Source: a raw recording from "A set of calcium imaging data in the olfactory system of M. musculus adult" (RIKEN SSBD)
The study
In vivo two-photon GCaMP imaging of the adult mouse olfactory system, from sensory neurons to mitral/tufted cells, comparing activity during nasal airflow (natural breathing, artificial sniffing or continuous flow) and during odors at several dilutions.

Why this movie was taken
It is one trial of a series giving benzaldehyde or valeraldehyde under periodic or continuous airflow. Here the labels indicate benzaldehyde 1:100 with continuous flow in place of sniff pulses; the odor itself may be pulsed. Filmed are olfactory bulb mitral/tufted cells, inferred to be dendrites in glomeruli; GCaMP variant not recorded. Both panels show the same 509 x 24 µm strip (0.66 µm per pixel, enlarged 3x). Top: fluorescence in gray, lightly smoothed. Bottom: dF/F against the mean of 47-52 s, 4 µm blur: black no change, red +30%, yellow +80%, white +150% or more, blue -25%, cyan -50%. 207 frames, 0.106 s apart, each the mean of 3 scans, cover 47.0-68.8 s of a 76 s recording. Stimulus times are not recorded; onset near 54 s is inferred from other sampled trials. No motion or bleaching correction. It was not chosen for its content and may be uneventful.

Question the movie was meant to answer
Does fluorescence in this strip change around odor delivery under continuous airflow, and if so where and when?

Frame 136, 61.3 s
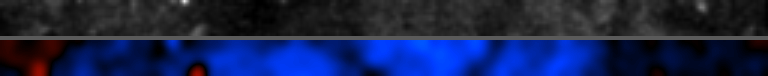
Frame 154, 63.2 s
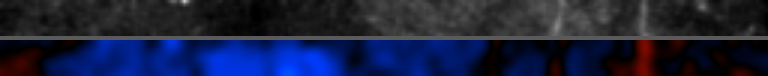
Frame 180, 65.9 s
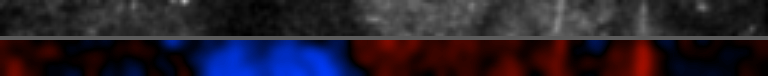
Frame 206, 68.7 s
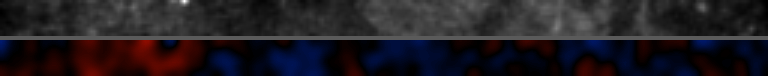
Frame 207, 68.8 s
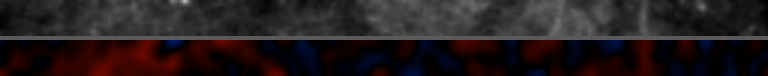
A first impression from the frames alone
The long suppression ends like a switch, while neighbouring glomeruli also change state. Seen: the first responder holds a plateau near -16 to -20% until about 67.4-67.7 s, then returns to baseline in little more than 1 s. Over about the same second, the middle glomerulus loses the roughly +6% level it had held since 65.6 s, and the outer patch rises to about +8%. Inference: simple recovery from adaptation or afterhyperpolarization should be gradual and local. A plateau followed by fast release, with changes of opposite sign next door, suggests a common event. Examples are a valve or flow change, residual odor finally clearing, a network state change, or an inhibitory circuit switching off. The notes report a similar recovery time in a repeat trial, which favours something time-locked.

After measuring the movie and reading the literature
A silenced glomerulus wakes late, on its own
In two of two matching trials in one mouse, the patch of olfactory bulb that responded first to a strong benzaldehyde train went quiet for about seven seconds after the last pulse and then brightened again within about a second, while its three neighbours had begun recovering four to six seconds earlier.

The cause of this event cannot be tested with these movies: there is no valve log, no input imaging, no varied train and nothing after 68.8 s. What can be tested is whether the release is real, repeatable and shared.

It is real and repeats in 2 of 2 matching trials. One area of the strip, with two lobes, responds to benzaldehyde about one frame before its neighbours, falls below baseline during the train and stays there afterwards. It begins to brighten at 67.9-68.0 s in the main movie and about 68.1 s in the repeat and is near baseline at the last frame. Onsets hold without gamma correction. A saturating exponential fits far worse than a hinge. The excerpt ends while the rise is accelerating, so its end as a switch is unseen.

The shared event is not supported. The sharp drop of the middle glomerulus occurs in 1 of 2 trials. The left glomerulus rises in both, mostly along an earlier ramp. The right glomerulus shows nothing, and 3 of 3 movies of other conditions show no strip-wide step then. Against this reading, two small patches rise above trend in the repeat, and the release lag between trials leans slightly to the recording clock. A flow change confined to this protocol remains possible.

Recovery is staggered: right about 62, middle 62.6, left 64 and the suppressed area 68 s, in the same order in 2 of 2 trials. Under periodic airflow all are later and the suppressed area does not release in view, so these times belong to a condition, not to a glomerulus alone.

The best clue to the plateau is absolute brightness. In 3 of 3 benzaldehyde trials the main lobe settles at 12.8-13.6 units from baselines of 28, 28 and 59, and the match holds column by column. I infer a silent floor beneath which recovery is invisible. The second lobe creeps upward before release and is slightly higher in the third trial; a threshold model fitted only with an implausible exponent; and loss of correlation between lobes is not significant.

Three-scan averaging spans 0.1 s and cannot make a seven-second plateau; motion and clipping are small.

The nearest paper opened reports suppression of excited glomeruli for seconds after odor. Others support loss of sensory drive or inhibition. What is left as new is the common floor and late, staggered release, in one strip; I did not find it in print, and the probable source paper could not be opened.

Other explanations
1. Valve or flow change near 68 s (15%). For: 2 of 2 continuous-flow benzaldehyde trials release within 0.15-0.25 s of each other; recovery lag between them (0.04 s and 0.12 s for the lobes) is shorter than the odor-train lag (0.17 s), leaning to the recording clock, but n = 2 and frames are 0.106 s. Against: rms step score near 67.8 s is 1.1-1.5 null SD in 3 of 3 other-condition movies; right glomerulus unaffected. A flow change confined to this protocol is not excluded.
2. Network state change or inhibition switching off jointly (15%). For: middle drop in 96, extra rises at x 10-25 and 112-119 in 97. Against: different neighbours in each trial; staggered recovery.
3. Residual odor clearing suddenly (5% as a sudden shared event; gradual clearing is a possible cause of the silence). For: the left glomerulus pulses until about 65-66 s in 98. Against: no matching step in neighbours.
4. Gradual local recovery without threshold: saturating exponential rejected; an accelerating local process without a floor (for example regenerative return of firing) is not excluded.
5. Motion, clipping, splice, averaging (under 5%): checks.

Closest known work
NEAREST: PMC13066794 (passages read): mitral/tufted glomerular dendrites in awake mice; glomeruli excited by odor are suppressed after offset, and post-odor patterns last seconds. Same: suppression outlasting odor in the same structures. Left as new: a floor shared across trials and a late, glomerulus-specific release; not in the passages read, but its traces were not seen.
PMC7198493 (passages read): OMP-knockout sensory neurons burst, are suppressed about 4.7 s after one puff, then fire again. Differs: mutant neurons in slices, not bulb output.
PMC8059884 (passages read): mitral/tufted calcium suppression nearly always accompanies reduced glutamate signal. Favours input origin.
PMC11908152 (passages read): high-affinity glomeruli respond less as concentration rises, through inhibition. Favours the circuit alternative.
PMC13116878 (passages read): resting glomerular calcium falls to a uniform low level under TTX. Makes a silent floor plausible.
PMC5890244 (passages read): sister mitral/tufted cells; weakly related.

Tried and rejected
Common event with opposite-sign neighbours: the sharp middle drop is in 1 of 2 trials and the left rise is mostly a ramp. Strip-wide protocol step near 68 s: absent in 98, 100, 102. Motion and clipping. Gamma handling: same onsets without it. Sigmoid as proof of a completed switch: midpoint undetermined. Thresholded-exponential model: implausible exponent. Between-lobe correlation as proof of silence: intervals overlap. Odor-locked versus clock-locked release: a 0.17 s difference in odor timing is too small. Colour-panel hinge fit in 97 did not converge. A 116 px shift in mid-movie 98 is a registration failure as the pattern changes.

